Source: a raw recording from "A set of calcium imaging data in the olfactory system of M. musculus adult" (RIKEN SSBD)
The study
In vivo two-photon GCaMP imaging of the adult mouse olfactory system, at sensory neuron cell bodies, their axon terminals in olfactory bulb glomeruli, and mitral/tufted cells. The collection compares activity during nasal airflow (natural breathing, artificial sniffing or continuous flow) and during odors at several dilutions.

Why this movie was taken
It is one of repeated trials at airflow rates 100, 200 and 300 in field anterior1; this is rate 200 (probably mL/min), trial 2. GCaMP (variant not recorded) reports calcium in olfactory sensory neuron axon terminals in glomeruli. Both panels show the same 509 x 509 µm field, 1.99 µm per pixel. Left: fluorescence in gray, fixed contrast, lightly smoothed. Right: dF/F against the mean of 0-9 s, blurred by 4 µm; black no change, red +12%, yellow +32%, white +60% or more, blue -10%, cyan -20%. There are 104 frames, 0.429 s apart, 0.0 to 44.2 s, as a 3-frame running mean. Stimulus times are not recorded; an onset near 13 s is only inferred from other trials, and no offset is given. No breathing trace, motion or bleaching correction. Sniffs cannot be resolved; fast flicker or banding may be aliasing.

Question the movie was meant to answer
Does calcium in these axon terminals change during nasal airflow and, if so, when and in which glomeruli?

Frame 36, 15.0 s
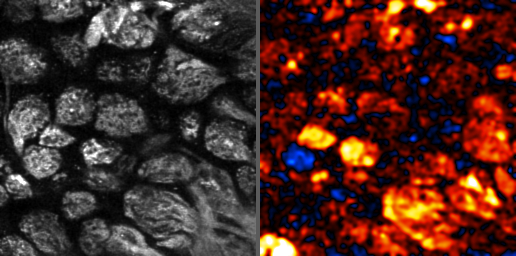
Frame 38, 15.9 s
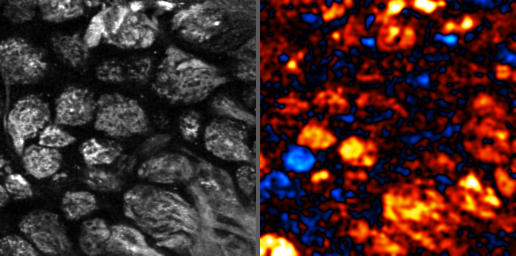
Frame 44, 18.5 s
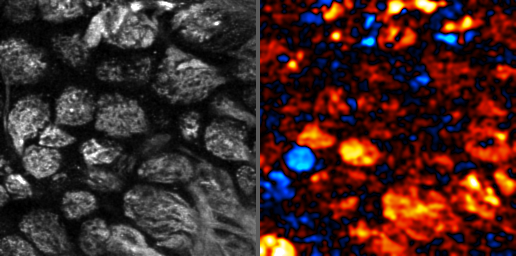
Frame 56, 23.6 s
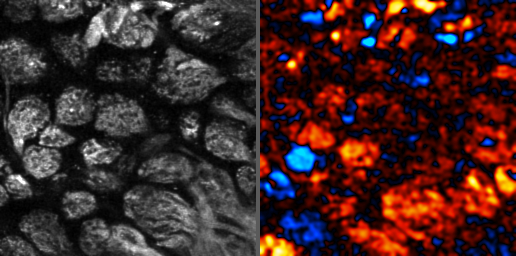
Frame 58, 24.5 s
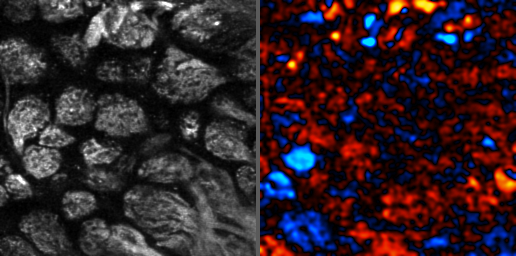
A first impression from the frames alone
One glomerulus lowers calcium late, deepens slowly through the airflow, and recovers over about 10 s after the excited inputs stop. Frames: the dip starts about 1.3 s after the first excitation. It fills nearly the whole outline, deepens toward the bottom of the scale by about 20-23 s, stays deep at 24.5 s when excited inputs have collapsed, and thins only by about 35 s. Both adjoining excited inputs keep the opposite sign. Known: many sensory neurons fire at rest, so a calcium decrease is possible, and presynaptic GABA/dopamine feedback exists. Inference: the kinetics are slower than GCaMP unbinding, so candidates are lowered tonic firing (airflow clearing a background ligand from the mucosa, refilling slowly afterwards), slow presynaptic inhibition, or a non-calcium cause such as pH or vessel dilation above the glomerulus. A glomerulus-specific off-going airflow channel would be notable.

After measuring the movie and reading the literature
Three smell-input glomeruli dim during nasal airflow
In one imaged field of a mouse's smell centre, a cluster of smell-nerve endings dimmed by about 15-31% during nasal airflow in 6 of 6 movies while its neighbours brightened, and it was slow to recover; the cause is untested.

The cause cannot be tested in these data: there is no cell-body recording, drug, reference dye or movie without airflow. What can be tested is whether the dimming is real, and it is.

In this field of sensory axon terminals, airflow brightens many glomeruli from about 13.5 s to about 24 s. One round glomerulus on the left does the opposite. It reaches -20% at 20-23.6 s, is still -17% at 24-26 s, and is nearly back by 33-36 s. The decrease fills the outline and stops there, although a touching glomerulus is bright. None of 330 equal-sized patches elsewhere is as low.

The same glomerulus dims in 6 of 6 movies: -15 to -17% at rate 100, -22 to -31% at 200 and -30% at 300. After subtracting unresponsive glomeruli the ranks do not overlap: 18-20%, 26-29%, 40%. With one trial at 300 and one field, this is suggestive only.

Neither movement nor processing explains it. Drift is at most 0.25 px. The inner texture scales down uniformly, and blurring cannot imitate the fall. Averaging three frames delays events by under a second. A vessel or pH effect confined to the glomerulus is not excluded.

The first account needs three corrections. A lower-left glomerulus also dims in 6 of 6 movies, and a bottom-left one in 5 of 6 (in 300_1 only relative to controls). Half the fall is complete about one second after excited neighbours rise. Recovery is the slow part, and is incomplete: a corrected 3-10% remains at 36-44 s.

The most telling result is at rate 100. In 2 of 2 movies two excited glomeruli nearby return almost to control by about 20 s while the dip persists. It therefore follows the airflow rather than these neighbours' activity, which weakens inhibition from them and vessel dilation driven by them. Against this, a corner glomerulus stays 13-19% up in both movies, so inhibition from another active input remains possible.

I favour lowered tonic firing of these receptor types in the nose (about 45%), over presynaptic inhibition (about 28%) and an optical cause (about 14%). This ranking is inference.

The nearest paper opened, PMC7335155, reports inhibitory odor responses in the same terminals; basal glomerular activity is partly airflow-driven, and clean air can suppress tufted cells. What may be new is a sustained, airflow-locked decrease in sensory terminals. The probable source, Iwata et al. 2017, was not readable and may show it. I score it as a solid new case of a known kind, mechanism open.

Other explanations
1. Presynaptic inhibition of terminals (GABA-B/dopamine) from other active inputs or postsynaptic cells: about 28%. For: terminals are recorded; delay and slow recovery fit; the corner glomerulus stays active at rate 100 in 2 of 2. Against: the dip outlasts the adjoining excitation in 2 of 2 rate-100 movies, and an opened paper cites strong evidence that GABA-B reduction is largely intraglomerular. Untested by drug.
2. Non-calcium optical cause (pH, vessel dilation above or inside): about 14%. For: no reference channel; seconds timescale. Against: the dip stops at the outline while a touching glomerulus brightens. Uniform scaling of the texture does NOT separate this from calcium.
3. Focus or tissue movement: about 4%. For: fixed blue/yellow pairs at the top of the field suggest local movement. Against: drift at most 0.25 px, texture retained, simulated blur cannot give the dip. True z shift is not measured.
4. Noise, bleaching, baseline or averaging: under 2%. 0 of 291-365 discs per movie is as low. A 3-frame mean widens a step by about 0.9 s only, and the dip lasts over 10 s.
5. Rebound after excitation: does not fit the target, but possible for the bottom-left glomerulus, which rises first in some movies.
Remaining probability: unlisted causes.

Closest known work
Nearest opened: PMC7335155 (passages): OMP-GCaMP3 mouse OSN terminals; inhibitory responses were more easily detected in glomeruli than in OSN cell bodies. Same: negative calcium signals in OSN terminals. Differs: odors, not airflow alone.
PMC13116878 (passages): glomerulus-specific basal activity, driven partly by spontaneous and airflow-evoked OSN firing; nostril plugging lowers it; no significant group change in clean air, with some single glomeruli slightly up or down during the manipulations. Same: basal activity that can fall. Differs: different reporter, minutes-long manipulations, no timed airflow step on terminals.
PMC6597857 (passages): suppression by clean-air inhalation in mitral/tufted cells; 21 of 231 superficial tufted cells suppressed. Same: suppression by air. Differs: postsynaptic, phasic.
Left as new: a sustained decrease in OSN terminals locked to airflow alone, in three glomeruli of one field.
Not opened: Inagaki et al. 2020 on inhibition in mouse OSNs (seen only as a citation); PMC7443284 and PMC4311857 were not in the open collection.

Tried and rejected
First reader's 'one glomerulus': three dim, one of them not in every raw trace. Full recovery in about 10 s: a corrected residue of 3-10% remains at 36-44 s in 6 of 6. Indicator kinetics alone: excited glomeruli switch off about 2-7 s earlier than the dip half-recovers at rate 200, but the fall is only about 1 s slower and is partly blurred by the 3-frame mean. Defocus: raised by the edge-inclusive slopes of a check, rejected by the inner-core and blur tests. Bright-at-rest predicts suppression: not significant. Drift, clipping, chance: rejected. The maps in a check have a dark-gap bias from an added offset and were used only for spatial pattern.

